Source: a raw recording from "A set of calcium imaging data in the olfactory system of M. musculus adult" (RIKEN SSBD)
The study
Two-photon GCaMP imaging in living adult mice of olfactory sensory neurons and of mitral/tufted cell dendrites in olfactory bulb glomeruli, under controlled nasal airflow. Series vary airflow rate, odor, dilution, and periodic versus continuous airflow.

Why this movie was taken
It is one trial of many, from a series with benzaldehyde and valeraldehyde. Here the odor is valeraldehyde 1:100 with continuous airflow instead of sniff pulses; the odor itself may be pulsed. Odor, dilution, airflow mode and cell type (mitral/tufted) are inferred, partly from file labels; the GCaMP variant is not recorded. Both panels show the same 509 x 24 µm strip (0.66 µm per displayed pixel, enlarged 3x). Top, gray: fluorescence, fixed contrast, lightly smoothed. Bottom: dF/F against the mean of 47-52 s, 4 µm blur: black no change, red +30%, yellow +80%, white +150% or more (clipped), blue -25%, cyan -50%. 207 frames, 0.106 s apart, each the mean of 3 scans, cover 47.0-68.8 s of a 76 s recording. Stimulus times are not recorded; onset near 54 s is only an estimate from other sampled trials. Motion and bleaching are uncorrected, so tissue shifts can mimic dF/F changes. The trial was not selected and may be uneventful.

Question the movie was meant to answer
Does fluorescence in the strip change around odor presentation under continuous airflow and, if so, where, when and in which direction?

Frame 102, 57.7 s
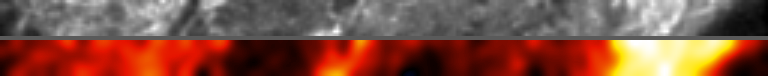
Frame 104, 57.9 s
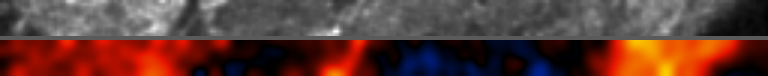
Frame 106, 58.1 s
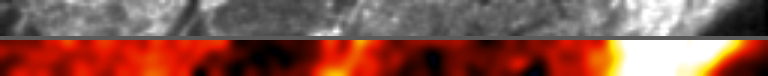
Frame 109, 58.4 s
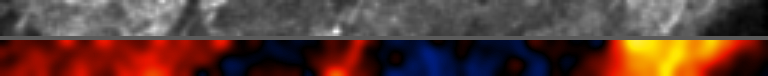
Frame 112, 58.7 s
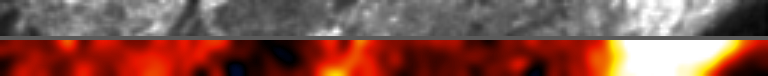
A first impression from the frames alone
Middle tufts pulse weakly, then dip progressively deeper below baseline while the neighbouring tufts are still strongly elevated. Seen: after an onset response near 95%, the middle stretch keeps pulsing in step but faintly. Its lows go from just below baseline (57.9, 58.4, 59.0 s) to about -10% at 60.9 s and -15 to -20% at 61.1-61.3 s. The dimming fills the stretch and stops sharply at the border with the dark-edge tufts, which are still about 50% up at 60.9 s. It then partly recovers within 1-2 s. Established: odor recruits periglomerular, short-axon and granule-cell inhibition, including between glomeruli. Inference: accumulating inhibition, perhaps from the strongly driven neighbour, could erode a real odor response and be unmasked when excitation stops. Neighbouring neuropil also dims by about 7%, so depth movement or lost tonic drive remain rivals.

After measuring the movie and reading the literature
Below-baseline dip appears when odor pulses stop
In all three trials, one patch of smell-processing dendrites that flashes during an odor falls 14-24% below its resting brightness when the flashing stops; in only one of the three is it clearly below rest while the odor is still on.

What is seen, in 3 of 3 trials: when the odor-locked pulses stop, the middle stretch of mitral/tufted dendrites falls below rest, by 17% here, 14% in the repeat and 24% with benzaldehyde. Here the neighbouring tufts are still at +25% one frame before the lowest point. The dip is uniform, sharply bounded on the right and well outside pre-odor scatter.

What is not seen in this movie: lows below baseline during the pulsing. The late lows average -3.9%, but quiet pre-odor windows give -3.5%; none of five late cycles goes below the pre-odor minimum, and the repeat agrees. Only benzaldehyde shows it, in five of five. Nor do the lows sink steadily: they flatten, then step down when no further pulse comes.

A hidden low level during the odor is still the better reading, but it is inference. Late pulses fall as fast as the last one through the same brightness, which a return to normal rest would not do. Simulated traces with no low level, or with one that begins at odor end, give an implied floor near -2%; the data give about -14 to -27%. This assumes one decay constant, two samples per cycle and no brief inhibition tied to each pulse, and its size varies with the constant chosen. The repeat trial looks like gradual build-up, which favours the first reader's idea; the other two look nearer to constant.

The cause is untested. Other tufts also undershoot after valeraldehyde, so a general after-effect of excitation contributes. With benzaldehyde they barely do, while the middle and the stretch left of the small bright structures do, and shared spontaneous fluctuation nearly vanishes. Once that left-hand stretch is subtracted the benzaldehyde dip is no deeper than pre-odor excursions, so it is not confined to one stretch. Inhibition by the bright neighbour is not specifically supported: with benzaldehyde it is weaker and out of phase, yet the dip is deeper. Reduced sensory input was not imaged.

Could processing make it? Averaging three scans and blurring by 4 um can smooth lows and spread edges but not create a 14-24% loss lasting many frames; the gray panel shows it too. The 21.8-s excerpt fixes the baseline to 47-52 s, and no bleaching correction was applied, but the dip partly recovers. Focus drift is not excluded.

The record names no paper and none was found. Suppression in mitral/tufted glomeruli is well known. Nearest is PMC8059884, where suppression in excited glomeruli was rare; that coexistence is what is left as new, from one field, probably one animal.

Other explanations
1. Post-excitation undershoot arising only when pulsing ends, about 0.25. For: right and left tufts also undershoot after valeraldehyde (-11 and -14% main; -18 and -17% in 61); valeraldehyde lows during odor are not below pre-odor lows. Against: simulation of a floor starting at odor end does not fit; in benzaldehyde right and left tufts barely undershoot while the middle and the stretch left of the small bright structures reach -24 and -17%.
2. Reduced receptor-neuron or tonic input (adaptation or receptor inhibition), about 0.2 as the source of the lowered level. For: pulses shrink after onset; published glutamate imaging finds calcium suppression mostly mirrored by glutamate. Input was not imaged.
3. Inhibition specifically from the right-hand neighbour, about 0.12. Against: with benzaldehyde the neighbour's last peak is lower (+89% against +145%, near clipping), its pulses are roughly antiphase to the middle's (r=-0.79 against 0.91 in main), and the dip is deeper and outlasts it. None of this excludes it.
4. Motion, focus or bleaching, about 0.07. Against: shift-insensitive, recovers, sharp border, other stretches bright at the same moment, 3 of 3 trials locked to the last pulse. Not excluded: focus; structural correlation at the dip fell to 0.84, and 0.66 in benzaldehyde, where response pattern also changes.
5. Scatter or out-of-focus light: bright neighbours would hide a dip, not make it. It can make the left-hand stretch partly copy the middle.

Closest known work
Nearest: PMC8059884 (opened), glutamate and calcium in mitral/tufted tufts. Same: pulse-locked, adapting and suppressive responses over repeated inhalations. Differs: suppressive calcium responses were rarely seen in glomeruli with excitatory glutamate signals (2 of 72 anesthetized, 5 of 92 awake). Left as new: pulses of excitation and a below-rest level in one stretch, with the low level exposed at odor end.
PMC11908152 (opened): mitral/tufted glomeruli, benzaldehyde and methyl valerate among odors; suppression scales with excitation of others, attributed to intra- and interglomerular inhibition. Differs: slow window measure; no floor or odor-end unmasking in passages read.
PMC6597857 (opened): inhalation-linked suppression with GCaMP6f, 9% of mitral and 2% of superficial tufted responses; single 0.25 Hz inhalations.
PMC3610170 (opened): glomerular GCaMP2 and sniffing, offset responses linked to sniffing. PMC8127944 (opened): plume tracking, no matching dip in passages read. PMC4219419 and PMC4672005 (opened): nothing matching in passages returned.
PMC6367436, PMC4585128, PMC7335155: abstracts only.

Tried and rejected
- Lows below baseline during valeraldehyde pulsing: not beyond pre-odor lows, 0 of 5 late cycles in each of 2 trials.
- Steady deepening to -17%: in main and benzaldehyde the late lows are flat, then step.
- No floor, or floor only at odor end: not matched in simulation.
- In-plane motion and additive offset loss: rejected.
- Loss of ongoing fluctuation in valeraldehyde: not seen (13.2 against pre-odor 7.4-29.2 in main; 5.7 against 4.0-12.6 in 61).
- Subtracting the stretch to the left: main dip still -16% at worst (pre-odor minimum -10); benzaldehyde shrinks to -8.8%, no deeper than its pre-odor minimum of -8.9, so there the dip is shared with that stretch.
- One script stopped on an unsupported argument and was rerun.

